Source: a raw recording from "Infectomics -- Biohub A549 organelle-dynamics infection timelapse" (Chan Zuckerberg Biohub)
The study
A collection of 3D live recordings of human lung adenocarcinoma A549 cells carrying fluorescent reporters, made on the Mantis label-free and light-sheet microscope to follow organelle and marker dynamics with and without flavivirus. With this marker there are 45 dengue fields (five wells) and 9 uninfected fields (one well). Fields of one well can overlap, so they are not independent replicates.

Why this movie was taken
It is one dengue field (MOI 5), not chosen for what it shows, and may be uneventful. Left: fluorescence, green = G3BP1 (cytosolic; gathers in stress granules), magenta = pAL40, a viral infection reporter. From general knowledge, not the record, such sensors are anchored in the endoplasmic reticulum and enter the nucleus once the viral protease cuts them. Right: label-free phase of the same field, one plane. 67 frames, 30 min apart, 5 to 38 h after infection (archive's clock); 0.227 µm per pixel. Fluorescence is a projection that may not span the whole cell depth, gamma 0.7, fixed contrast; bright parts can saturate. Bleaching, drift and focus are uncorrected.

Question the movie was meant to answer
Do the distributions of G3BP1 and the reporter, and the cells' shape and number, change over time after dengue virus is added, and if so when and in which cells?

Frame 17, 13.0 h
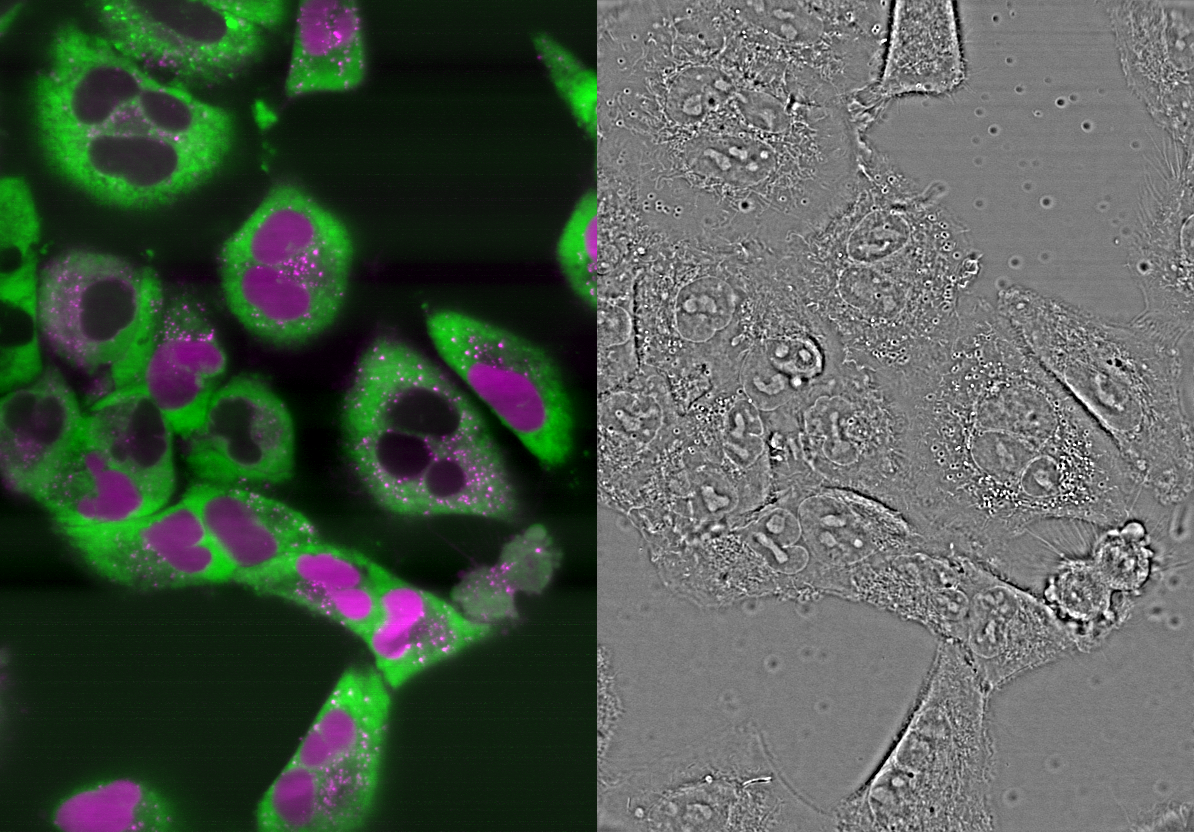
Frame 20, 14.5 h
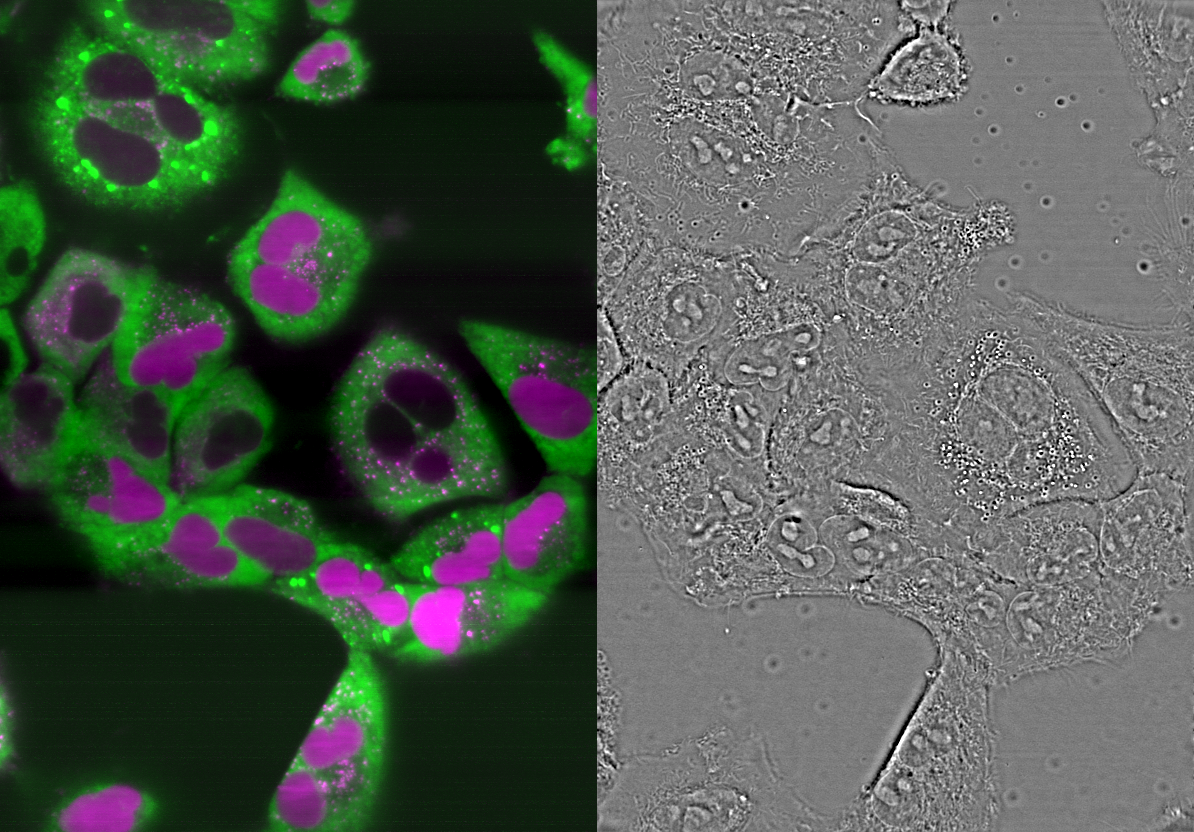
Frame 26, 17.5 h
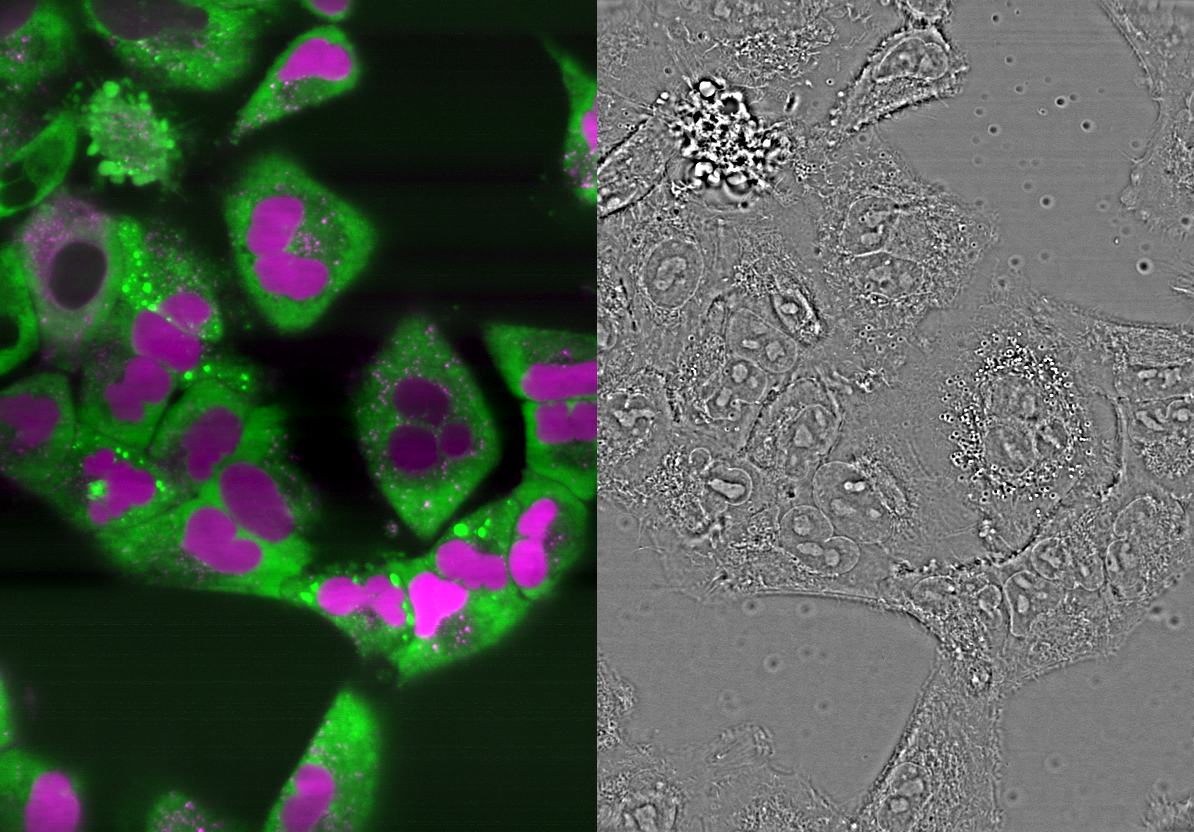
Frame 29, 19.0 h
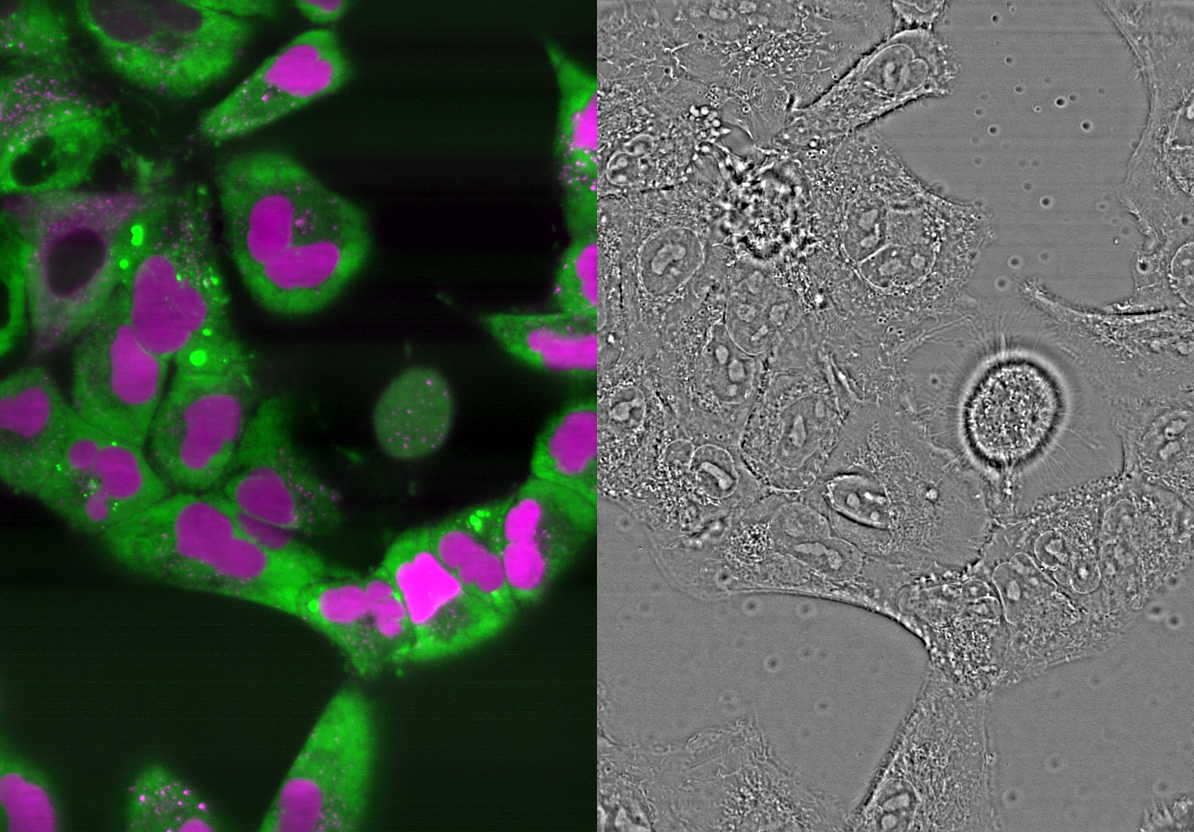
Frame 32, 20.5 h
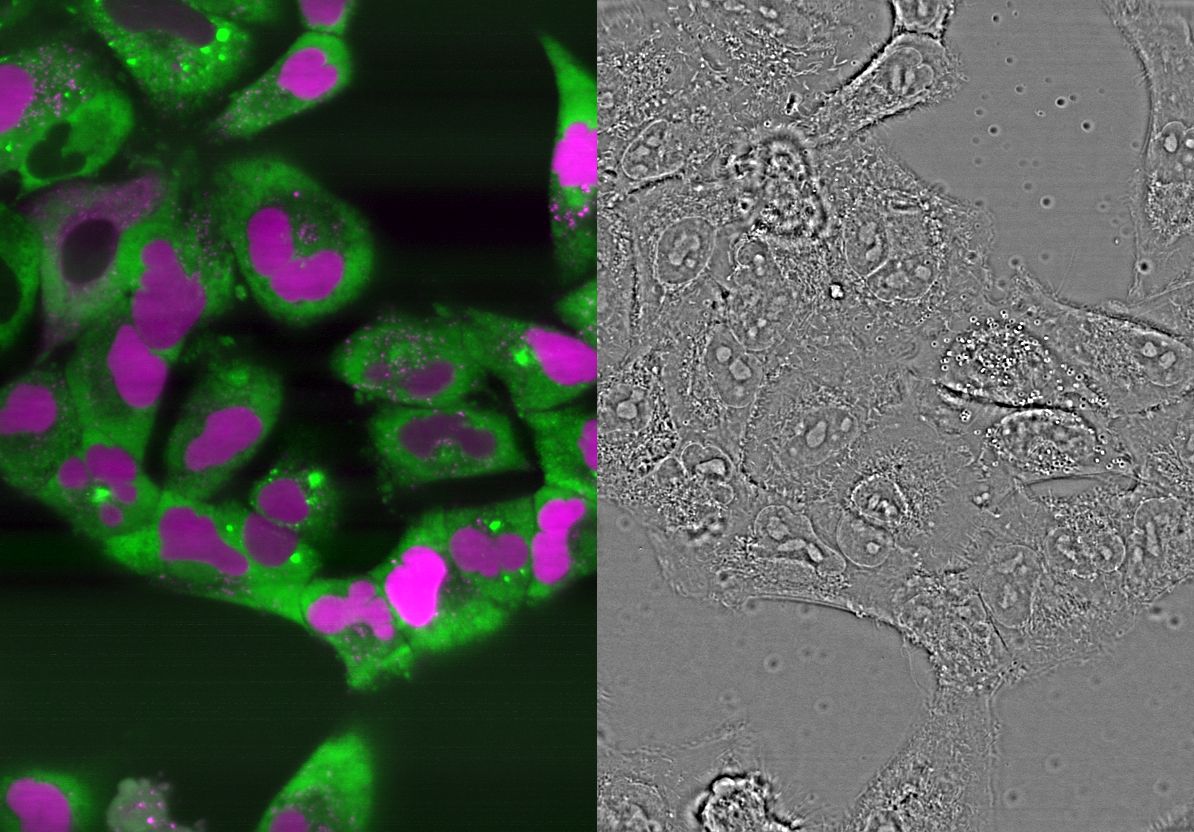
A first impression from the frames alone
One cell repeatedly assembles and dissolves G3BP1 foci for over 20 h, with persistent large foci before collapse. Seen: foci at 13 h, nearly diffuse at about 18-19.5 h, foci again from 20 h, small at 23 h, larger at 25 h, scattered at 25.5 h, then large foci persisting from about 29.5 to 35 h before collapse at 35.5 h. Known: oscillating stress granules are described in some other RNA virus infections. Inference: a damped or ratcheting cycle of translation arrest and recovery that finally fails to reset. Focus changes or cell movement at the edge could mimic part of it.

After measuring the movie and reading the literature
Stress-granule-like foci vanish, return before cell collapse
In one cell of a dengue-treated culture, clumps of the stress-granule protein G3BP1 appeared at 13 h, were gone from its visible part at 19-19.5 h, came back at 20 h and then persisted and grew until the cell collapsed at 35.5 h.

One cell at the upper edge of this dengue field gathers G3BP1 into bright foci, loses them, gathers them again and collapses with large ones. The claim rests on 1 fully measured cell, and until frame 41 only its lower part is in view. Tests that would settle it, 3D stacks and a translation readout, are not available.

In that cell compact foci number 0-2 until 12.5 h, jump to 10 at 13 h, decline to 2 by 16 h, are 0 at 19-19.5 h, return to 8 at 20 h and 15 at 21.5 h, stay at 5-10 to 27.5 h and at 9-20 until collapse at 35.5 h. Condensed signal is 8.8%, 0%, 11.8%, 1.2% and 22.5% at the corresponding peaks and troughs, over a floor of 2.6%. A brief relapse at 17-17.5 h appears in the count but not in this signal.

The projection could hide foci that move in depth. Against that, frames 28-30 are as sharp as frames 37-38, where 7-9 foci are detected, and foci vanish and return across the whole visible cytoplasm. I put this rival at 15%.

Is the cell infected? Its nuclear-to-cytosolic reporter ratio climbs from about 1 to about 4, starting near 13.5 h, but mostly because the cytosolic signal fades; the nucleus brightens little. Infection is inferred, and the same ratio was not measured in uninfected cells.

Of 9 focus-bearing cells inspected in this field, 2 re-formed foci. The second had 6-11 foci at 14.5-18 h, none at 21.5-22 h, 5-8 at 22.5-23.5 h and 1 at 24 h, with some neighbour signal in its region. Six showed a single or persistent episode and one was unresolved. Foci formed in 3 of 3 other dengue movies, but no re-formation was seen in the cells and frames sampled (0 of 3). Two of 2 uninfected movies, from one well, had almost none.

Reversible stress granules are the likely identity; the cause is untested. Two separate stress episodes fit as well as a feedback oscillator. A ratchet that fails to reset is unsupported: a trinucleate neighbour collapsed after its first episode.

The record reports nothing on this. The nearest paper opened, Roth 2017 (PMC5225315), says that dengue-infected Huh7 cells formed few sporadically oscillating stress granules, citing Ruggieri 2012, which could not be opened. What remains new is an example in A549 cells, not a new behaviour.

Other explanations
1. Two separate stress episodes, then terminal stress (about 50%, compatible with reversible stress granules). For: one complete off phase, irregular intervals, 6 of 9 inspected cells with a single or persistent episode. Against: nothing decisive.
2. Projection or cropping: foci leave the projected depth or the visible part and return (15%). For: top of cell cut off until frame 41; projection may not span cell depth; frame 27 is soft. Against: frames 28-30 are as sharp as frames in which foci are detected; foci go and return across the whole visible cytoplasm.
3. Late foci (28-35 h) differ from early ones, e.g. irreversible aggregates or RNase L-dependent bodies (20%). For: larger, perinuclear, persistent. Against: continuous with foci present since 20 h; RNase L bodies are described as small puncta (abstract only).
4. Imaging stress or reporter overexpression without virus (5-10%). For: infection of this very cell is only inferred. Against: 2 of 2 uninfected movies almost free of foci, but one well and every second frame.
5. Wrong cell followed (3%). Against: continuous nucleus at 30 min steps; the frame 41 shift is a stage move.

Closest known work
Nearest paper opened: PMC5225315 (passages; Roth 2017). It states 'we found previously that infection of Huh7 cells with DENV induced few sporadically oscillating SGs', citing Ruggieri 2012, and then detects no SGs in DENV-infected Huh7 by eIF3B staining. Same: dengue, oscillating SGs. Differs: liver cells. Left as new: a description of 1 measured A549 cell (and 1 partly measured) with live G3BP1 and a protease reporter in the same cells.
PMC3873964 (Ruggieri 2012, 'Dynamic oscillation of translation and stress granule formation mark the cellular response to virus infection'): tried, not in the open collection; known here from the citation only. It is the main precedent.
PMC13497286 (passages): live G3BP1-GFP in SFV and MHV infection; SGs form and dissolve, no re-formation for SFV. Other viruses, single wave.
PMC10653888 (passages; abstract): PKR-dependent p-eIF2alpha peaks at 24 h in DENV and ZIKV infection; passages returned no SG time course.
Not opened: PMC2045667 (abstract; DENV in A549, unfolded protein response with translation attenuation); PMC8857493 (abstract opening; flavivirus SG disassembly through VCP-NPL4); PMC3355096 (abstract opening; GADD34 and chikungunya); PMC6399301 (abstract opening; circadian SG control by eIF2alpha, no infection).

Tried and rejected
White top-hat measure: floor about 1-6% before any visible focus, from cell and nuclear edges; not used for foci. Local-threshold excess: strict floor 2.6%, so 15-18.5 h and 26 h are not separable from background by it. Compact-spot count: floor 0-2, adopted. Period analysis not attempted: one full sequence. Diffuse-signal rise as proof of release: dropped, equally high at 14.5-15 h with foci present. Reporter ratio as proof of infection: dropped, driven mainly by cytosolic loss. B2 cell with foci from frame 4 (6.5 h) to about frame 24, cleared by frame 26: no return in sampled frames to about 46. B1 cell: small foci from about frame 34 persist to 60, no cycle in sampled frames. Ruggieri 2012 could not be opened and topic searches did not return it.

